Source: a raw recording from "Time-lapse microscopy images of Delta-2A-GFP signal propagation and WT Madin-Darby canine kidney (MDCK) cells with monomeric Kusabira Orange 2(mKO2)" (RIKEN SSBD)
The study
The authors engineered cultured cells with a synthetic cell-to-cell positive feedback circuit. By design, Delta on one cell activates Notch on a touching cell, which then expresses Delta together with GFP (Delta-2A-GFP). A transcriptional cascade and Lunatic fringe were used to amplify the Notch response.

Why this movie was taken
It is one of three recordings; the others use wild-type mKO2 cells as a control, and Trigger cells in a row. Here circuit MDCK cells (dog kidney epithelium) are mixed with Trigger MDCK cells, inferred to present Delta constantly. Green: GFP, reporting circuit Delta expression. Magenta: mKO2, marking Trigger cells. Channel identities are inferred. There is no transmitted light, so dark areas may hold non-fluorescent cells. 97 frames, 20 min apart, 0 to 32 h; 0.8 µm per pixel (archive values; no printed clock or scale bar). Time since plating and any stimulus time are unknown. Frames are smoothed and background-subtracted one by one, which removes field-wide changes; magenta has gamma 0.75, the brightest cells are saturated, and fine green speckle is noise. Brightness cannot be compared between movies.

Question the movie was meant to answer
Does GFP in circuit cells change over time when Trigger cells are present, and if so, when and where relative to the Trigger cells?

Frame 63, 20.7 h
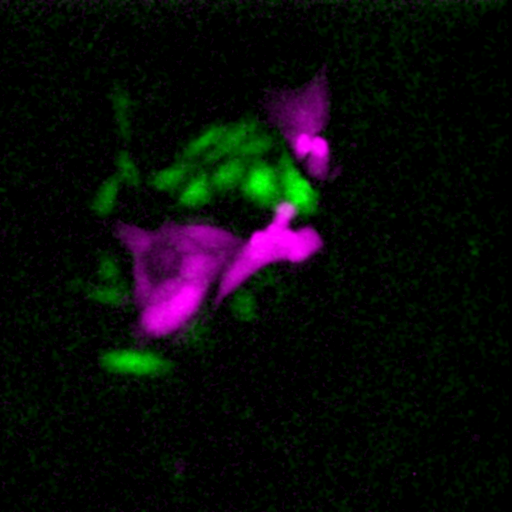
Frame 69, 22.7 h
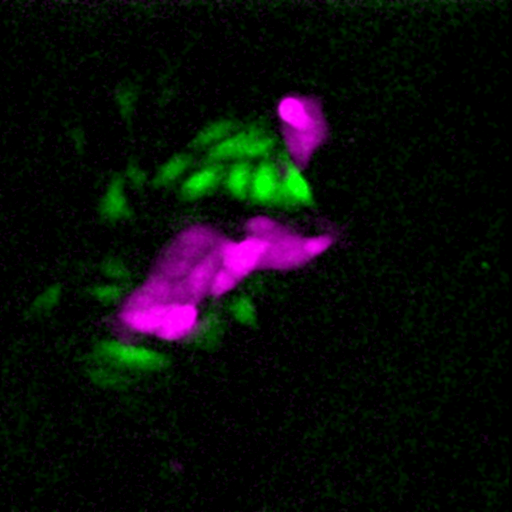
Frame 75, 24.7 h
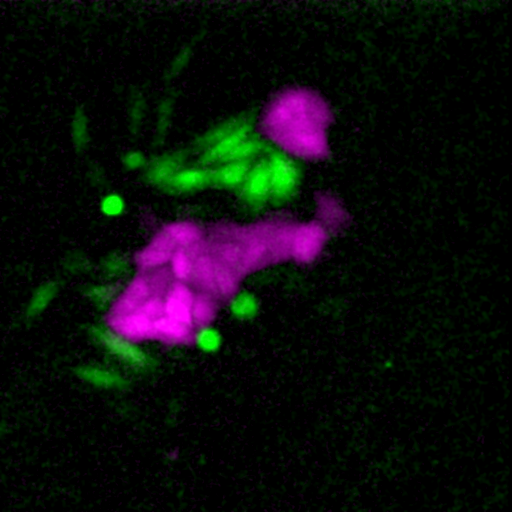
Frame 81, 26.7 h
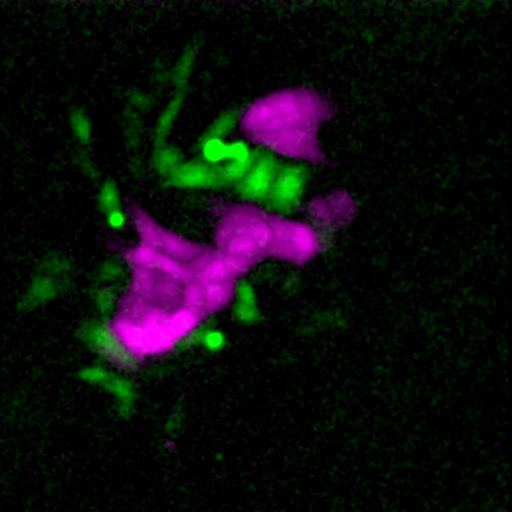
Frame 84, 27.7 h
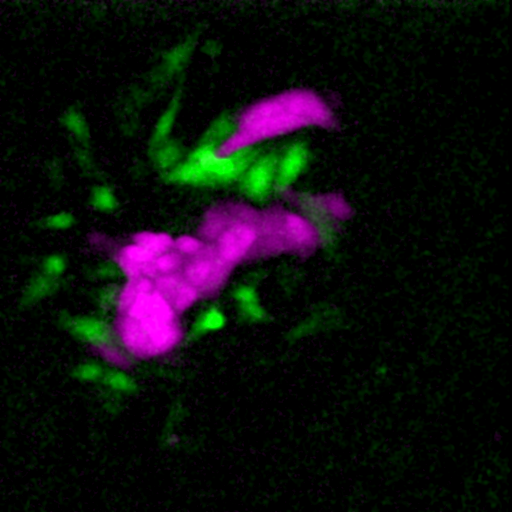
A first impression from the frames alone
A dark strip about one cell wide lies between two Delta sources for about 10 h without switching on. Seen: after Trigger processes retract near 19 h, a GFP-negative, mKO2-negative strip separates the cluster from the island. Despite local Trigger protrusions and changes in width, it persists until about 29 to 30 h. If circuit cells fill it, they would touch Trigger cells on one side and Delta-expressing ON cells on the other, the strongest input in the field, yet they stay below detection for longer than the first responder seems to have needed. Inference: these cells may be refractory (low Notch, silenced circuit), or the strip may be bare substrate, very flat cells, or a boundary where ON and Trigger cells sort apart.

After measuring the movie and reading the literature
The dark strip is not dark throughout
A strip between two groups of signal-sending cells that looked switched off for ten hours carries faint green signal in its left part for about eight of those hours, and only its centre reads as empty, for about three to four hours, so the movie does not show cells that refuse to switch on.

First, what cannot be tested. The movie has no transmitted light, membrane or nuclear channel, so nobody can say whether the strip is filled with cells, whether they touch both Delta sources, or how much Notch they carry. The wild-type control never forms a matching gap, so repetition is untestable. Everything below is one strip in one movie.

The first reader saw a dark strip between the bright GFP cluster and the Trigger island from about 19 to 30 h and proposed refractory cells. A low-signal gap is there, median width mostly 9-21 um. Its parts differ.

In the left part, more than 10 px from bright green, the signal exceeds every placement of the same mask in empty field in 24 of 24 frames from 21.3 to 29.0 h. Before that, in 6 of 6 frames from 19.3 to 21.0 h, it does not, nor in frame 89. It rises away from the cluster in 22 of 29 frames; 7 frames go the other way. In the middle, 13 of 19 testable frames are indistinguishable from empty field, ten of them consecutive (20.7-23.7 h): a true dark pocket lasting about 3-4 h before it closes. The right part is too narrow to test: one frame only.

Could processing create the faint green? The null and halo tests use single frames that were already smoothed and background-subtracted; averaging was used only for patch outlines, whose frame-to-frame overlap is therefore inflated. Glow from isolated bright objects is gone by 7 px (9 sampled), and red edges without GFP nearby read 4.4, at field level. The cluster is larger than those objects, so wider glow is less well excluded. Raw data were not available. Conversely, the impression of darkness is easily made by display contrast beside saturated cells.

Most likely the left signal is one or two weakly responding circuit cells, but extensions of cluster cells remain possible: a cluster lobe withdraws there just as the signal starts. Dim patches are ordinary here: 1-7 per sampled frame elsewhere near the island, and 0-2 near the smaller wild-type island (4.4 versus 1.35 per 1,000 px of perimeter, strip excluded from the count). These are patches, not verified cells.

A 10 h refractory strip is therefore not supported. A dark interval of 3-4 h in one pocket is shorter than the roughly 6 h of movie before the first responder was clearly visible, though its contact time is unknown.

The source paper was not readable. The nearest paper opened, PMC9270970, reports variable receiver responses and silencing in another system. Nothing new is claimed.

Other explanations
1. Thin or out-of-focus extensions of bright cluster cells cause the left green: for, a cluster lobe retreats there about 21 h, just when the signal starts, and 7 of 29 frames show no rise away from the cluster; against, 22 of 29 do. About 25%.
2. Refractory or low-Notch circuit cells throughout the strip: against, 24 of 24 left frames 65-88 show GFP; could hold only for the middle pocket (about 3-4 h) and the left part before 21.3 h (about 2 h), where no cell is shown. About 5%.
3. Pocket is bare substrate or an unlabelled flat cell: undecidable. Field-level green does not show occupancy, since a fitted background was subtracted and the control gave no consistent Trigger-like deficit.
4. ON and Trigger cells sort apart: against, they touch or overlap on the right at frames 60-64 and 84-97; no sorting measure made. Under 5%.
5. Halo, background fit, smoothing or mKO2 bleed-through makes the left green: against, isolated-object halo, red-edge ring and the equally placed middle part; those 9 objects are smaller than the cluster, so a wide cluster glow is less well controlled. About 5%.

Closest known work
No paper found reports such a strip; nothing is claimed as new.
Nearest opened: PMC9270970 (passages), synNotch sender/receiver stem cells. Same: receivers vary, response on/off in samples, explained by receivers without sender contact and by transgene silencing in some lines. Differs: synNotch, no Delta feedback, stem cells, no strip.
PMC7411240 (passages): review including Delta silencing Notch in the same cell at extreme levels; mechanism only.
PMC3111533 (abstract and reference passages): model of Notch-Delta mutual inactivation; theory.
PMC13232235 (passages): contact relay in fibroblasts; adds a diffusible inhibitor.
PMC10112234 (passage): review of contact-dependent patterning and sorting.
PMC11577002: tried, not open.

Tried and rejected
Corrected after checking: the whole-core excess in a check (above the null maximum in 29 of 31 usable frames 58-90) includes light within 10 px of the cluster; with those pixels removed the left part is not above null in frames 59-64, so the earlier onset is withdrawn. The count of dim patches in a check (3-7) included the strip's own patch; excluding it and sampling 29 frames gives 1-7.
Peak tracking jumped between objects, not used. The 'upper rim' halo control was contaminated by dim neighbours. The dark-column count in a check used a red threshold of 2-3 levels, too sensitive. Green inside Trigger cells versus field as an occupancy test: main movie lower, WT inconsistent.

